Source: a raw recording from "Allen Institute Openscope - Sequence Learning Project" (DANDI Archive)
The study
Head-fixed mice on a running wheel passively watch three 2 s greyscale natural clips (A, B, C) while two-photon imaging covers four visual cortical areas at two depths each. Random-order sessions come before and after training on the fixed order A-B-C. The study asks whether neurons come to predict a learned sequence, and whether this is common to several areas.

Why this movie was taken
One of many recordings, not chosen for what it shows. Awake male mouse 683238, 108 days old, Cux2-CreERT2;Camk2a-tTA;Ai93(TITL-GCaMP6f), three earlier training sessions on record; anteromedial area (AM), 157 µm deep, 33 min into the session. GCaMP6f in upper-layer excitatory neurons brightens with firing. Left: fluorescence, fixed contrast. Right: same field as dF/F against each pixel's clip median, 0% black to +51% white, extra smoothing; flickering speckle is noise. 142 frames over 59.32 s, about 0.42 s apart, each averaging four raw frames, so fast events blur; 1.21 µm pixels; motion-corrected. Clip onsets (s), the rest grey: A 6.8, 14.8, 18.8, 24.8, 26.8, 28.9, 44.9, 48.9, 52.9; B 38.9, 46.9, 54.9; C 2.8, 22.8, 40.9, 50.9, 56.9, 58.9. Running speed 0 throughout.

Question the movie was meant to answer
Which cells, if any, change brightness, when, and is there any relation to the clips or grey screen?

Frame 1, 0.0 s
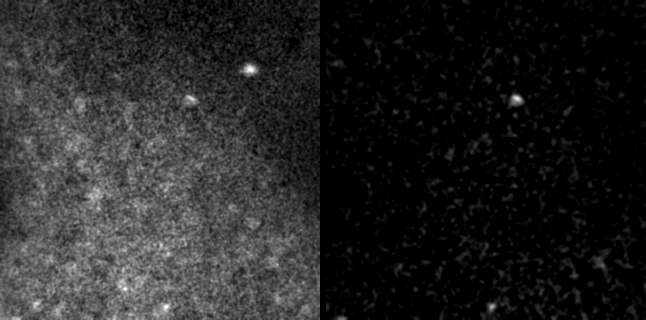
Upper-layer excitatory neurons of area AM, a higher visual area in mouse cortex, fill this plane 157 µm down, with their dendrites and axons forming the hazy glow between them. These cells pool input from primary visual cortex, other cortical areas and thalamus, and known work shows their firing also depends on arousal and locomotion. When one fires, calcium enters through voltage-gated channels and binds GCaMP6f, which brightens within tens to hundreds of milliseconds and fades over roughly a second, so each flash reports recent spiking. The experiment asks whether clips A, B and C, here in random order, drive particular cells, and whether training on A-B-C has left predictive responses.

The mouse is still. The recording opens 1.2 s into a clip A that began before the first frame and gives way to grey at 0.8 s. The population is mostly quiet, yet one neuron in the upper tissue stands well above its own median, so it has probably just fired while A was on screen; later A presentations must show whether A drove it. A weaker spot near the lower edge may be a second active cell. The brightest cell in raw fluorescence barely registers in dF/F, so it is near its usual level; strong expression or persistently high calcium could explain that. The darker upper region probably reflects a vessel's shadow or sparser labelled tissue.

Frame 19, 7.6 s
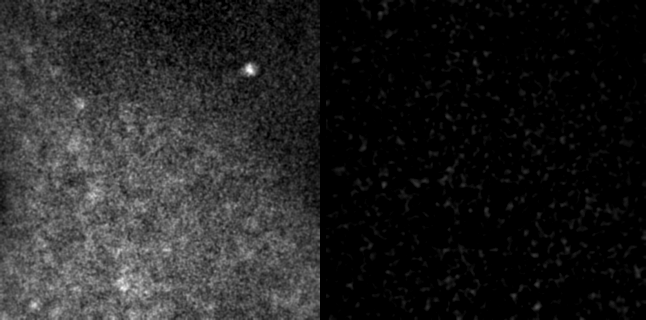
Single neurons take turns firing as clip A ends and during grey, and the population then falls quiet, with no sign of a broad response to either clip. The upper neuron active at 0.0 s is fading by 0.4 s and back near baseline by 1.3 s, as is the spot at the lower edge, which fits brief bursts. At 0.8 s, just as A gives way to grey, a central neuron and another in the lower tissue light up together; late clip content, the change of screen or chance could each explain them. By 1.3 s a different neuron, beside the darker tissue at the far side, has lit up. It saturates the dF/F scale from then until 2.5 s, so it probably kept spiking. A weaker neighbour joins it at 2.5 s.

Both of these cells precede clip C at 2.8 s, so C did not evoke them. By 3.8 s the strong cell has almost returned to baseline, so its firing stopped around clip onset. The clip may have suppressed it, or a spontaneous burst may simply have ended; one trial cannot separate these, or show prediction. During C only faint spots appear, and 0.8 s into the next A no cell stands out. The steadily bright cell is unchanged, again suggesting high resting fluorescence.

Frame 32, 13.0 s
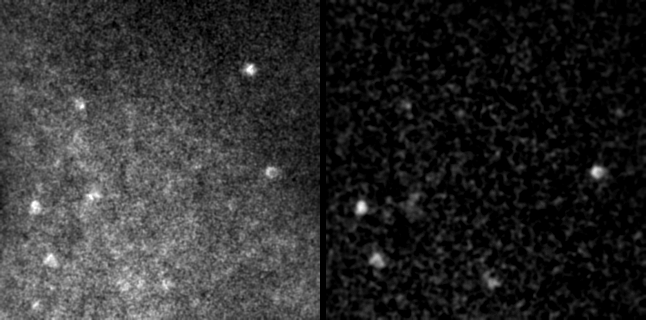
One neuron repeats its firing late in clip A, and then several neurons become active on the grey screen. The one clear cell during A appears at 8.4 s, 1.6 s after onset, and is gone by 9.3 s. It is the upper neuron that was active 1.2 to 1.6 s into the A already running when the recording began, so two presentations now place its firing late in the clip, an early sign of visual drive. As A ends, at 8.8 s, a central neuron lights up; it is the one that did so at the previous A-to-grey switch.

By 9.7 s two widely separated neurons are active on grey. The one beside the darker tissue is saturated from 10.5 s and then declines, while the other dims and brightens again by 11.8 s, which suggests repeated bursts. A third is saturated by 10.9 s and is gone by 12.2 s, when a fourth saturates and then starts fading. A weaker cell joins by 12.6 s. Some active cells look like rings, as expected when GCaMP6f fills cytoplasm but not the nucleus.

These staggered onsets, up to nearly 4 s after the clip, argue against one synchronous response to clip offset. Spontaneous network activity is more likely, perhaps with an arousal change, and not from running. The faint background also rises after A, but about equally over bright and dark tissue and without altering the contrast of resting cells, so light from the monitor is a likelier source than neuropil or focus.

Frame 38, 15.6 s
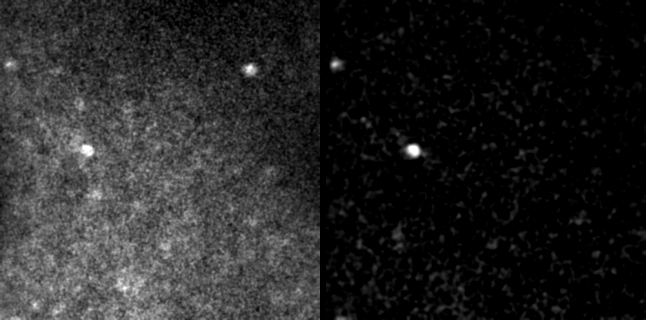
The grey-screen activity dies away before clip A returns, then different neurons fire in its first second. The cell beside the darker tissue saturates at 13.5 s, so it probably fired a strong new burst, and stays bright at 13.9 s. It falls sharply by 14.3 s, leaving a weak signal, as calcium is cleared and GCaMP6f releases it. The other three active cells fade from 13.5 s, and by 14.7 s the plane is nearly silent.

A starts at 14.8 s. By 15.1 s a previously quiet neuron saturates, and it is still bright at 15.6 s, timing that fits a visual response with sustained or repeated spiking. However, no cell stood out 0.8 s into the previous A, so this is either an unreliable response or a chance burst. A second cell, quiet until now, brightens at the field's edge by 15.6 s, 0.8 s into the clip; the weak flicker nearby during grey came from a separate neuron. The faint background has also dropped, evenly across the tissue and with resting cells as sharp as before, so a darker clip image sending less stray light to the detector is the likeliest cause. A remains on, so the upper neuron's late-A timing can be tested next.

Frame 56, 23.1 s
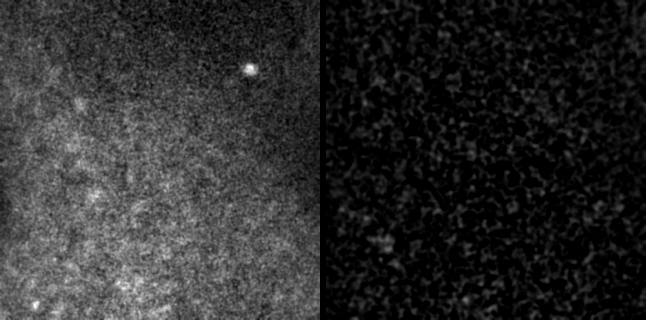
Clip A drives the upper neuron at the same late moment in both presentations here, the clearest stimulus-locked firing so far. It lights up by 16.0 s, 1.2 s after onset, and again with a saturating burst at 20.2 s, 1.4 s into the A that starts at 18.8 s. It did so 1.2 to 1.6 s into the first two A clips as well, so it has followed all four. Two lower-tissue neighbours also become active about 1.0 to 1.4 s into both presentations. The edge cell returns at 19.4 to 19.8 s, repeating its early-A timing at 15.6 s, and the central cell that fires as A ends is weak at 16.8 s and clearer from 20.6 to 21.0 s. A thus recruits a short sequence of cells, each probably tied to particular clip content.

The strong early-A neuron of 15.1 s does not follow this rule. It is back near baseline by 16.8 s and stays dark when A returns, which weakens the case that A drives it reliably.

On grey, a neuron in the central lower tissue saturates at 21.5 s and a lower-edge neuron, already faint at 20.6 s, peaks at 21.9 s. Both are quiet by 23.1 s, when a faint spot appears in the lower tissue 0.3 s into C. The faint background falls late in each A and recovers on grey, following the screen as stray light would.

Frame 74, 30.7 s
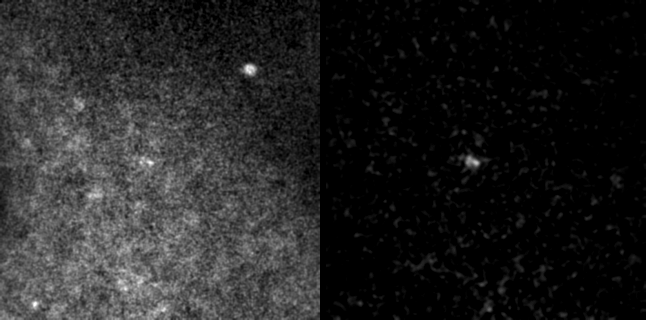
Three presentations of clip A run back to back, and the same set of neurons fires in the same order in each, strong evidence for clip-locked drive. The edge cell comes first: it saturates 0.9 s into the first A (25.7 s), returns at 27.3 to 27.8 s in the second and at 29.4 s in the third, with another cell at the field's corner active alongside it. The upper neuron follows 1.3 to 1.4 s after onset, clear at 26.1 s, saturating at 28.2 s and weak at 30.3 s. A lower-tissue neighbour accompanies its first two bursts.

The central cell comes last, at 26.9, 29.0 and 30.7 s, so it fires as each A ends. The first two of these fall 0.1 s into the next A, and with a calcium indicator their spikes probably came at the close of the preceding one. It does so whether A or grey follows or precedes, which fits late clip content better than a response to grey.

During C, before these, a corner neuron brightens at 23.6 s and is strong at 24.0 s, about 1.2 s after onset, with a weaker cell near the opposite lower corner; the faint lower-tissue spot of 23.1 s persists to 23.6 s. The upper neuron's bursts differ several-fold in size, so its gain varies although its timing holds. Nothing here isolates prediction.

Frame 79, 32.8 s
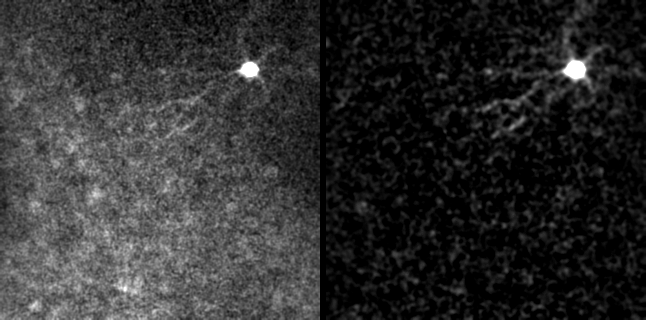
A single neuron fires an exceptionally strong burst on the grey screen, 1.9 s after clip A ended. It is the steadily bright cell, near its median through 32.4 s, yet at 32.8 s its soma saturates and several branching dendrites light up around it. Spikes probably travelled back into the dendrites and opened voltage-gated calcium channels there. Local dendritic spikes could add calcium, but soma and dendrites brighten within one averaged frame, so their order is hidden. This large rise shows a responsive neuron whose indicator had not been saturated at rest, favouring strong expression over very high resting calcium.

The late-A cell fades after A ends at 30.9 s. A cell beside the darker tissue is active from 31.1 to 32.0 s, and a few others flash weakly. No clip is on and nothing else joins the strong burst, so it is probably spontaneous, though a delayed offset response is possible.

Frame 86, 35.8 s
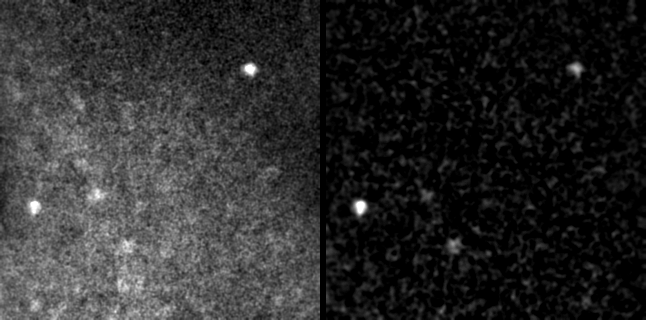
The strong burst is ending, and its calcium signal leaves the dendrites much sooner than the soma. The dendritic signal has dropped to about a third of its peak by 33.2 s, when mainly the stretches near the soma remain, and is at baseline by 34.1 s, while the soma saturates through 33.7 s and is still above its median at 35.8 s. Thin dendrites have more membrane per volume, so pumps and exchangers probably clear calcium from them faster. Their smaller signal also sinks into noise sooner. Resting cells keep their contrast over these frames, so a change of focus does not explain the loss. The slow somatic decay probably reflects a large calcium load, perhaps with a few later spikes.

Other neurons keep firing in turn on the grey screen. A cell beside the darker tissue appears as a ring at 33.2 s, saturates at 33.7 s and is nearly gone by 35.8 s, while a lower-edge cell flashes at 33.7 s. At 35.3 s two more light up: one then saturates, the other fades. Clip B is not due until 38.9 s, so this staggered firing is probably spontaneous.

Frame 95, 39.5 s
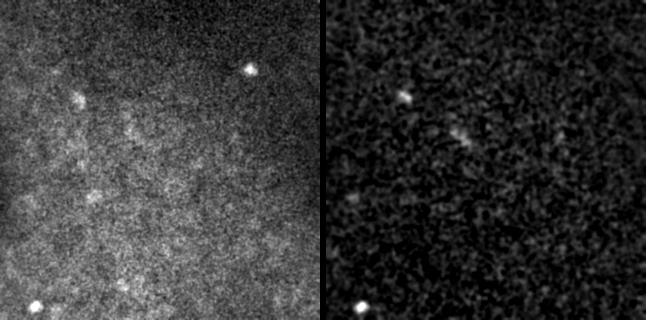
The last grey-screen bursts die away, then two neurons fire just before clip B and others brighten after it starts. The strongly bursting cell fades into the background by about 37.9 s, some 5 s after its peak. The side cell, saturated at 35.8 s, declines overall, with a small renewed rise at 37.4 s, and is nearly gone by 38.7 s, as expected once its spiking stops and calcium is cleared.

A lower-edge neuron, just detectable at 38.3 s, saturates at 38.7 s while a weaker neighbour is active. Both begin before B's onset at 38.9 s, so B probably did not evoke them. One coincidence after eight seconds of grey cannot show anticipation.

By 39.1 s, 0.2 s into B, an elongated, process-like signal appears in the upper-central tissue, perhaps a dendrite or two neighbouring cells, and it is still there at 39.5 s. By then the saturated cell is dimming, its neighbour is dark, and a previously quiet upper neuron is clearly active 0.6 s after onset. The timing of both new signals fits a visual response. The faint background also rises, uniformly and without softening of resting cells, as brighter clip images leaking to the detector would do; it does not explain these local signals. Later B trials must test them.

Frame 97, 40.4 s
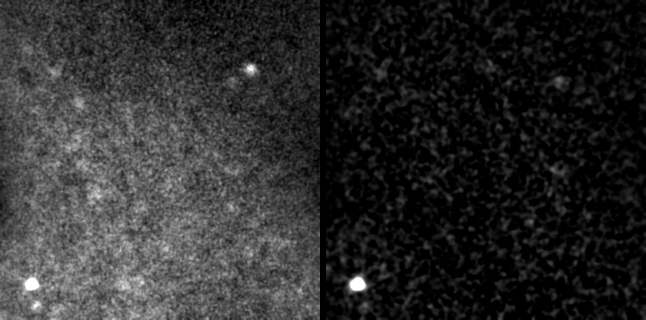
A different neuron fires late in clip B, while those active near its start fall silent. The neuron lies just above the lower-edge cell and shows nothing at 40.0 s, yet it saturates at 40.4 s, 1.5 s after onset. A rise from baseline within one averaged frame points to a tight burst of spikes. The lower-edge cell is still visible in raw fluorescence below it, so these are two separate neurons. The new one is also distinct from the weaker cell seen beside the lower-edge cell at 38.7 s, which lay farther along the tissue, but it did brighten weakly at 24.0 s, 1.2 s into a clip C, so its drive may not be exclusive to B.

The early-B neuron has dimmed by 40.0 s and is nearly gone by 40.4 s, while the elongated signal is lost by 40.0 s. Both fit brief firing. The whole field also dims slightly, but resting cells keep their contrast, so a darker clip image is a likelier cause than focus and the fall of these cells is real. Two other cells are only weakly active. Late clip content could drive the strong burst, but so could chance; the B trials at 46.9 and 54.9 s will test this.

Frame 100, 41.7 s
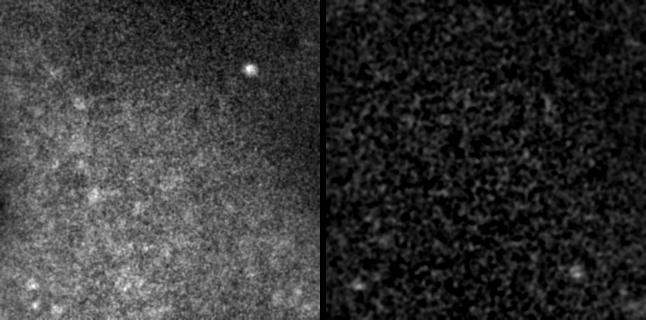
The late-B burst ends as clip C follows B directly at 40.9 s, and C's first 0.8 s evokes only weak activity. The neuron that saturated at 40.4 s shrinks to a smaller bright core at 40.8 s, is faint by 41.2 s and fainter still at 41.7 s. A fall this quick fits a short burst followed by calcium clearance and release from GCaMP6f, without sustained firing into C.

A neighbour of the steadily bright cell, weak at 40.4 s, peaks at 40.8 s, 1.9 s into B, and is lost by 41.2 s, which fits a brief burst late in the clip. During C, a faint ring-shaped cell appears in the lower tissue at 41.2 s, 0.3 s after onset, and is much weaker by 41.7 s. It matches the faint spot at 23.1 to 23.6 s, 0.3 to 0.8 s into the previous C, so C may weakly drive this cell early. Another weak cell shows near the lower edge at 41.7 s. The faint background dips at the end of B and brightens in early C, evenly across the field, following the clip images as stray light would.

B then C matches part of the trained order, but one pairing without a strong or widespread response cannot show prediction or its absence.

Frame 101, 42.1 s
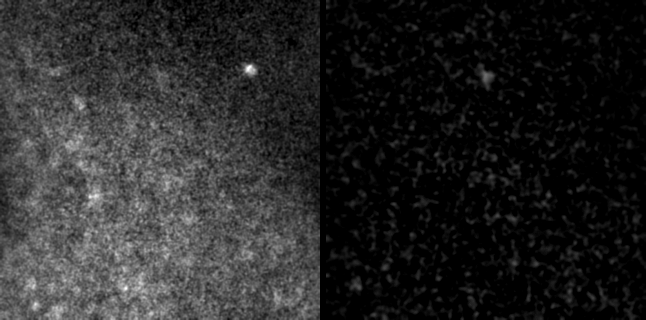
Clip C, now 1.2 s old, still draws no strong response from this plane, and the population looks even quieter. The weak lower-edge cell active at 41.7 s is lost in the background, as is expected after only a few spikes. The late-B neuron's remaining signal is barely detectable.

The faint background also falls across the whole field. Calcium clearance in individual somata would not do that, and the drop is similar over bright and dark tissue while resting cells keep their contrast, so neither a focus shift nor quieter neuropil fits well. The background fell at nearly this point of the previous C (24.0 s), so a darker stretch of clip, with less monitor light reaching the detector, is the likeliest cause. The quiet of the cells is therefore probably real.

One new, modest signal appears in the upper tissue, with a faint matching glow in raw fluorescence. It rises against the general dimming, so a neuron may have just fired a few spikes, but its diffuse shape could also be a dendrite. Its persistence, and later C trials, must decide.

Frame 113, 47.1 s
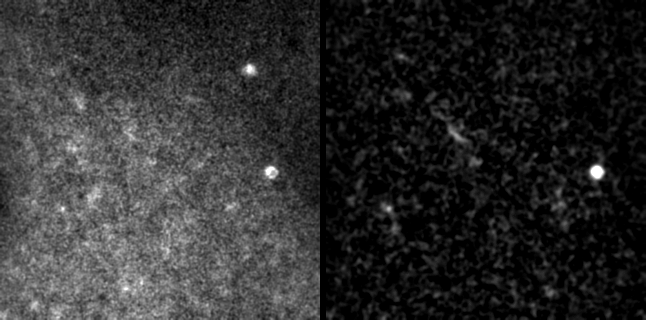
The population stays sparse through the end of clip C and the grey screen, then clip A again brings its neurons on in order. The diffuse upper signal at 42.1 s is gone by 42.9 s, so it was at most a brief event. On grey, one neuron in the lower tissue is clearly active at 43.3 s and has faded by 44.6 s, with weaker spots elsewhere, probably spontaneous firing.

A starts at 44.9 s. The edge cell is weakly active at 45.4 s, as is typical 0.5 s in. A lower-tissue neuron is moderately bright then, saturates by 45.9 s and is declining by 46.3 s; it was also active about 1 s into several earlier A clips. The upper neuron saturates at 46.3 s, 1.4 s in, its usual moment, and the central cell appears at 46.7 s as A closes. After 14 s without A the sequence returns intact, which supports visual drive. The first two have faded by 47.1 s, as calcium is cleared.

B follows at 46.9 s. A ring-shaped neuron beside the darker tissue saturates at 47.1 s, so close to the switch that late A, B onset or chance could explain it. The faint oblique streak is the same process-like signal seen 0.2 s into the previous B, suggesting that B's opening drives it. This A-B pair matches the trained order, but one coincidence cannot show prediction.

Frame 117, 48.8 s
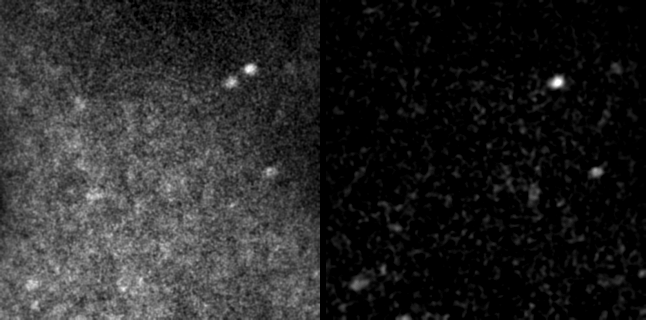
Three neurons fire during clip B at the same points as in its first presentation, strong evidence for clip-locked drive by B. The early-B neuron in the upper tissue returns at 47.5 s, 0.6 s after onset, exactly as at 39.5 s. A neuron just above the lower-edge cell shows nothing at 48.0 s, saturates at 48.4 s, 1.5 s after onset, and is much weaker by 48.8 s. The steadily bright cell's neighbour is weak at 48.4 s and strong at 48.8 s. Their positions and order match the late-B cells of 40.4 and 40.8 s, so they are probably the same neurons, each driven by particular clip content. That first B followed grey and this one followed A, so the responses do not need A before them, favouring visual drive over learned order. The B at 54.9 s is the next test.

The cell beside the darker tissue saturates from 47.1 to 48.4 s, so it probably kept spiking, then falls sharply. It was silent during the first B and has fired long bursts on grey, so this one is probably spontaneous. The faint background dips at 48.8 s as it did late in the first B, without loss of cell contrast, so stray light from the clip is likelier than focus and the declines are real.

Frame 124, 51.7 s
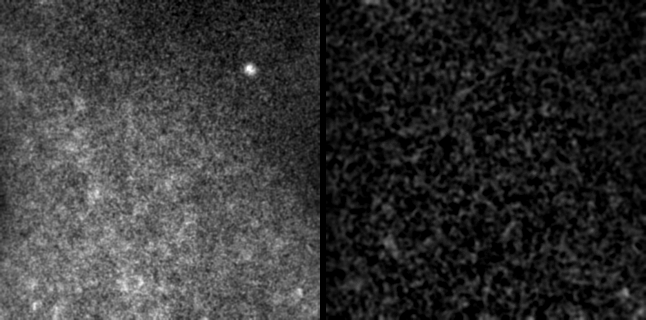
Clip A again recruits its neurons one after another, and the plane falls nearly silent once C begins. The steadily bright cell's neighbour drops almost to baseline by 49.2 s, ending its late-B burst. The cell beside the darker tissue brightens again then, but it was already visible before A's onset at 48.9 s, so A alone cannot explain it.

At 49.6 s, 0.7 s into A, the edge cell and the corner cell saturate, repeating their early-A timing. The upper neuron follows at 50.1 to 50.5 s, 1.2 to 1.6 s in, as in every A so far. The central cell, with a process-like streak nearby, brightens at 50.9 s as the clip ends. The other corner's neuron also rises from 49.6 to 50.5 s; it was strongest during C at 24.0 s, so it is less selective. This A followed B, and earlier ones followed grey, C or A, so the order of these cells depends on the clip on screen and not on what came before.

C starts at 50.9 s. The faint lower-tissue cell appears at 51.3 s, 0.4 s in, and lingers at 51.7 s, its third C with this timing. Little else is active. C has been weak after grey, B and now A, suggesting it drives few cells here.

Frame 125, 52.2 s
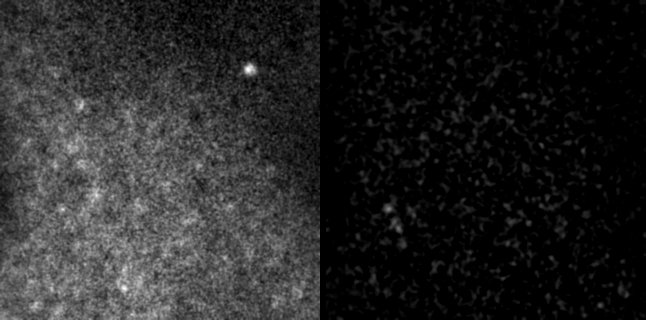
The plane stays nearly silent 1.3 s into clip C, with no strong somatic response, so this presentation again recruits few cells here. The lower-tissue cell that brightened just after onset has faded, and so has the weak signal near the lower side corner at 51.7 s, as expected after at most a few spikes.

One new candidate appears close to that lower-tissue cell: a short chain of weak spots rises while its surroundings dim, with a small matching spot in raw fluorescence for the brightest. Similar spots lay at the same places at 47.1 s, which favours a real structure over noise. It could be calcium in a beaded stretch of dendrite or several weakly active cells, but it is far below the earlier bursts.

The faint background falls across the field, as it did 1.2 s into C at 42.1 and 24.0 s. The drop is uniform, and resting cells keep their contrast, so it most likely follows a darker moment of the clip through stray monitor light. It says little about neuropil, and it does not hide strong firing.

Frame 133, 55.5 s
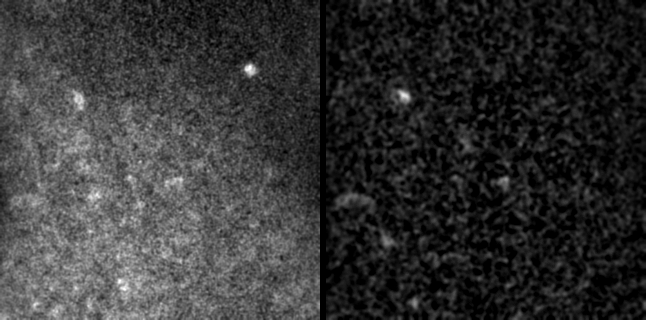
Clip A recruits the same neurons in the same order once more, so clip-locked drive is now well supported. Late in C, the weak chain of spots persists to 53.0 s, so it was probably real calcium activity, and a weak ring-shaped cell joins it at 52.6 s. Both are gone by 53.4 s.

At 53.4 s, 0.5 s into A, the edge cell is strongly active, then fades by 53.9 s. Two lower-tissue neurons active at about this phase of earlier A clips brighten at 53.9 s, with the upper neuron, which saturates at 54.3 s, 1.4 s in. The upper neuron has now risen in all ten A presentations, always between about 1.0 and 1.8 s, although in one only weakly, so particular late content probably drives it. It is nearly dark by 55.1 s. The central cell rises at 54.7 s and is still bright at 55.1 s, again marking the end of A.

B began at 54.9 s. The oblique, process-like streak appears 0.2 s in, as in both earlier B clips. At 0.6 s the early-B neuron fires, for the third time in three presentations and with undiminished size. The faint background swings up with B, as before, and follows the screen.

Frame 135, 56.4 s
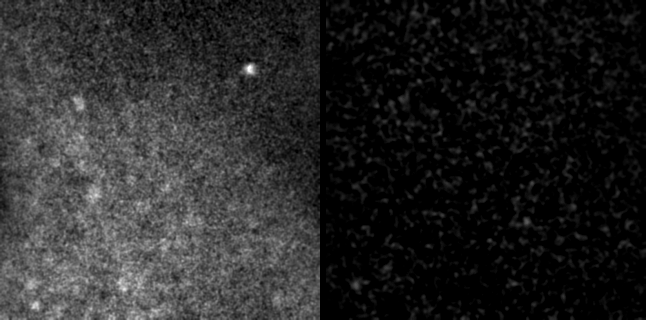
The plane quiets as clip B continues, but one late-B cell may be firing weakly on schedule. A faint spot rises just above a lower-edge cell at 56.4 s, 1.5 s after onset, with a matching spot in raw fluorescence. It lies where the neuron that saturated at this phase of both earlier B presentations lay, so its timing has probably held for a third time with a much smaller rise, perhaps from fewer spikes. The signal is close to the noise, so by itself it is modest support for clip-locked drive.

The early-B neuron stays active at 56.0 s, then is nearly lost by 56.4 s, a decline much like those in the first two B clips. The other weak signals and the oblique streak have faded. The background falls as it does at this point of every B, probably because less light from the screen reaches the detector. It cannot by itself shrink the contrast of an active cell against its surroundings, so the late-B cell's weak response is probably real. The bright cell's neighbour, last active about 1.9 s into B, is not yet visible.

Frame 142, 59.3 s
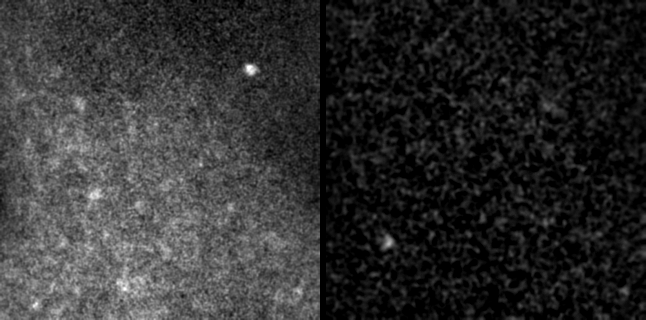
Both late-B neurons now fire on schedule for a third time, so clip-locked drive is the best-supported reading for them. The cell above the lower-edge cell, faint at 56.4 s, is stronger at 56.8 s as the bright cell's neighbour lights up, 1.9 s into B. Both are lost by 57.2 s. Both rises are smaller than in the earlier B clips, while the early-B neuron kept its size, so the weakening is not shared by the whole plane. B followed grey once and A twice, so their firing does not require A first, and this does not demonstrate sequence prediction.

The lower-tissue cell is active 0.3 s into C (57.2 s), undetected at 58.1 to 58.9 s, and active again 0.4 s into the second C (59.3 s). It also rose faintly just after onset at 23.1, 41.2 and 51.3 s, so five of six C presentations show it, and C probably drives it early. It was briefly active 0.6 s into the last B too, so its preference is not exclusive. A fainter upper signal recurs with it. The faint background rises at both times, as stray screen light would, but uniformly, so it cannot create these local spots. A corner cell peaks at 58.9 s, at the C-C switch, so its trigger is unclear.

Overall, a few neurons follow A, B or C with repeatable timing amid spontaneous firing; prediction remains untested.

